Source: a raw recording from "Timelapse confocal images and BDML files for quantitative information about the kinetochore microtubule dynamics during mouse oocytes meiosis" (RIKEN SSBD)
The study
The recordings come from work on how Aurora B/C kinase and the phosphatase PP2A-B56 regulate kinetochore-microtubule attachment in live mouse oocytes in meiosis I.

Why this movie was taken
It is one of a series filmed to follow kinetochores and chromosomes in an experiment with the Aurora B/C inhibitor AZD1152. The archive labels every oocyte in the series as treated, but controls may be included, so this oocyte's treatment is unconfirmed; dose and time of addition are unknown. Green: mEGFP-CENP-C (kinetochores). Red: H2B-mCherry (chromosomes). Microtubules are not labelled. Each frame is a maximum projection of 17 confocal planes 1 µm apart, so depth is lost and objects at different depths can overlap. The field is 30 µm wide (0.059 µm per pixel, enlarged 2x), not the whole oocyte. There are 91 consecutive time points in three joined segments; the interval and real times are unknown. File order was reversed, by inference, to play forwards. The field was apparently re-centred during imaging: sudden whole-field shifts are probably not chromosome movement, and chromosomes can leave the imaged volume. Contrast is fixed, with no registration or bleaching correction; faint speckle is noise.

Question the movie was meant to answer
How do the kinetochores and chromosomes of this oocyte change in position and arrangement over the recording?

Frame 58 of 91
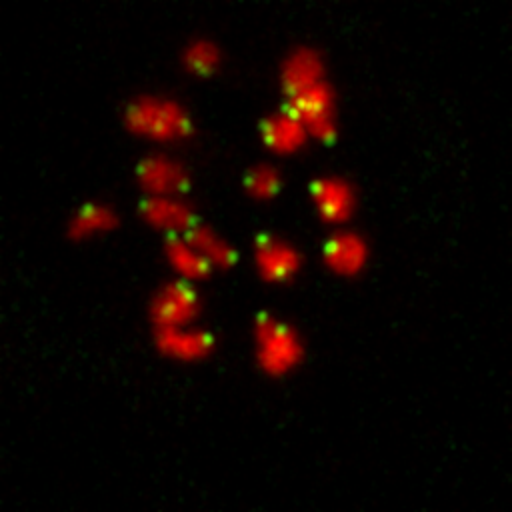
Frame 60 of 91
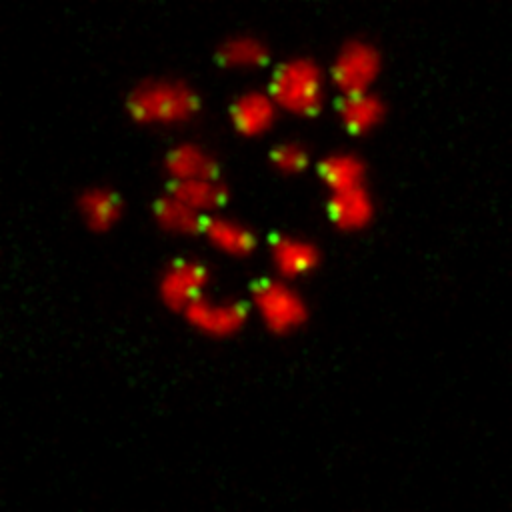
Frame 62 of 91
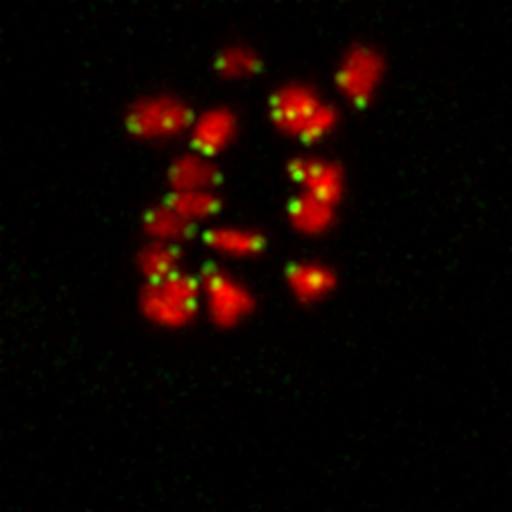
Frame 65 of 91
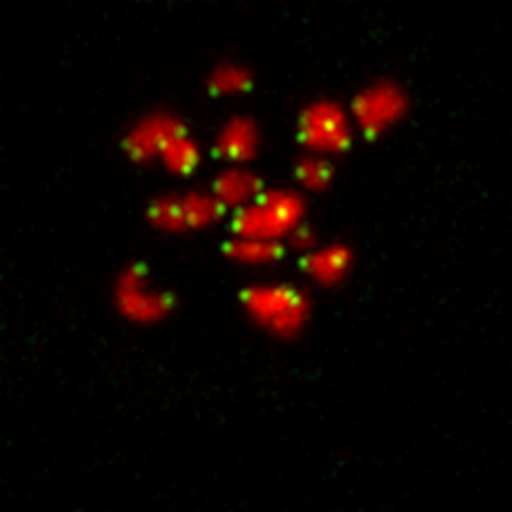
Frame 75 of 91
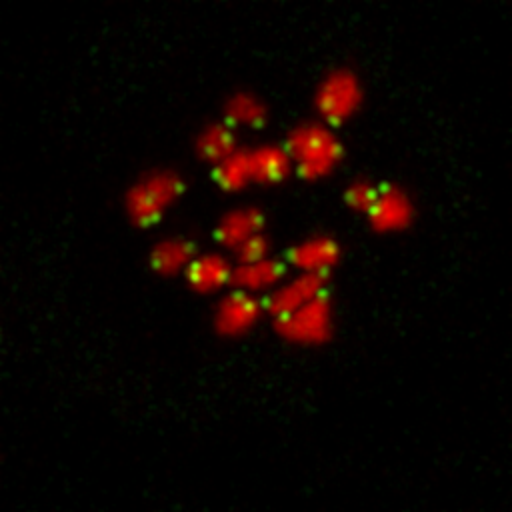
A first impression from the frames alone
A first gathering is reversed and an open belt-like arrangement returns before final compaction. Seen: the group narrowed from about 18 to 15 µm along the likely axis by frame 62. It then widened to 17 µm at frame 65, about 18-19 µm at frames 76-78 and 19-20 µm by frame 82, with outliers around a sparse interior at frame 80, before collapsing to about 12 µm at frame 86. Inference: early congression was attempted and lost, with bivalents redistributed over the microtubule mass before a second gathering. The notes treat the intervals separately and do not single out this contract, reopen, collapse sequence. A change of viewing angle could imitate part of it.

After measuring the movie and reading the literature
Chromosome gathering pauses and partly widens, cause unclear
In one mouse egg the chromosomes drew together, looked about 14% more spread out for a few frames in the flattened image, then collapsed into one mass; the flattened movie cannot tell whether the brief widening was chromosomes moving apart or the whole group turning.

The test that would settle this, a radius in three dimensions, cannot be run: only maximum projections are available. Whether the chromosomes really spread again therefore remains open.

What is seen, in one oocyte: after nuclear breakdown the bivalents separated into an open ring and then gathered. Their projected radius fell from about 7 µm to 5.4-5.5 µm around frames 69-74, rose to 6.17 µm at frame 78, and collapsed below 3 µm by frame 88. Kinetochore spots alone show the same rise, 4.91 to 5.57 µm. The first reader was right that the decline is not steady, but frame 62 was not the minimum, the group was still contracting at frame 65, and it was contracting again by frame 82. Edge loss, field shifts and loss of kinetochores do not explain the rebound. Projection could: turning a structure that is deep along the line of sight would widen it.

A rigid turn alone cannot explain the overall gathering or the final collapse, whose projected widths break the limits that rotation sets. The rebound stays within those limits. Seventeen bivalents followed by eye fit a 60-degree turn to 0.63 µm, better than all 60 shuffled sets but only just (their best is 0.65), and held-out bivalents are predicted worse than by interpolation. Kinetochore vectors and brightness do not decide. Adding a free size to the turn found no expansion.

Individual movement is my best reading, at about even odds. Six of 17 bivalents, the central ones, tightened while eleven spread, and leaving out four of 17 removes the net increase. But these groups were chosen after the fact, removing the largest single contributor leaves part of the rise, the chromatin's median and 70th-percentile radii rise broadly, and the identities of two key bivalents rest on one large jump.

Of three other recordings, one (L11) shows a radius rebound of the same size, but there only unaligned bivalents drift beside a stable plate and the median radius does not rise; one (L14) is weak; one (L13) never gathers.

The nearest opened paper describes a highly dynamic phase between belt and plate in mouse oocytes. What is left is a measured example in one oocyte, with its cause untested. The source paper could not be read, and treatment is unconfirmed, so nothing can be said about Aurora B/C inhibition.

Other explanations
(1) Whole-group turn (about 30%). For: a rigid 3D structure turning about 60 degrees, mostly about the vertical image axis, fits 17 bivalents over six frames to 0.63 µm rms against 2.48 for in-plane motion; sd grows in x (3.53 to 4.86), not in y (4.15 to 3.74); it would also explain F1/F2 parting if they overlapped in depth. Real data beat all 60 shuffled sets (p about 0.016). Against: the margin is tiny (null median 0.69, minimum 0.65); leave-one-out prediction is worse than interpolation (median 0.81 vs 0.70 µm, rms 1.08 vs 0.96); H2B brightness does not follow fitted depth (rho -0.23 to 0.28). Kinetochore vectors fit both alike. Not excluded, not shown.
(2) Coherent loss of a first congression (about 17%). For: broad rise of median radius; both directions along the axis of the stretched bivalents. Against: central 6 of 17 tighten; no plate had formed at the trough, so there was no completed alignment to lose.
(3) Field shift, edge loss or bleaching (<3%): checks are against it.
Separate result: a purely rigid turn cannot explain the whole gathering or the final collapse. It requires every minor projected sd to stay at or below every major sd; f45 minor 4.73 exceeds f70 major 4.21, and f78 minor 3.78 exceeds f86 major 3.08. This assumes brightness weighting is stable; it was measured in L12 only.

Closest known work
Nearest opened: PMC3816256. It describes mouse oocyte meiosis I: bivalents slide over a microtubule ball to a prometaphase belt, invade the elongating spindle in a 'highly dynamic phase', reach a plate, then oscillate with low amplitude. Same: dynamic motion between belt and plate. Left over: a measured projected re-spread of about 14% in one oocyte before collapse.
PMC12457643 (opened): belt, spindle elongation, stretching; misalignment with reduced Kif11. No reopening in passages read.
PMC3898714 (opened): univalents in Mlh1-/- mouse oocytes move back and forth along spindles; univalents, not bivalents.
PMC11442388 (opened): AZD1152 and misalignment in meiosis II; different division.
PMC11423871 (opened): meiosis II spindles translate and rotate during imaging, out-of-plane ones discarded; turning is a practical confounder.
PMC2615114 (abstract only): oscillating achiasmate chromosomes in Drosophila prometaphase I.

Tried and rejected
Structure-from-motion as a tilt test: good fit at 60 degrees, but shuffled controls fit almost as well. Per-frame scale added: 0.63 to 0.62 µm, scales 0.92-1.00, no sign of true expansion, which is mildly against real spreading. H2B brightness as depth: uninformative. Kinetochore vectors: turning and static fit alike (dof-adjusted 0.245 vs 0.226 µm per component, n=74). Automated kinetochore linking: median residual 0.33-0.63 µm, not used for conclusions. Covariance test: rejects rigidity for the large contractions, cannot for f70-78. My earlier claims that the outer edge hardly moved, that four bivalents carry the whole change and that L11 shows the same thing were too strong and are narrowed here.

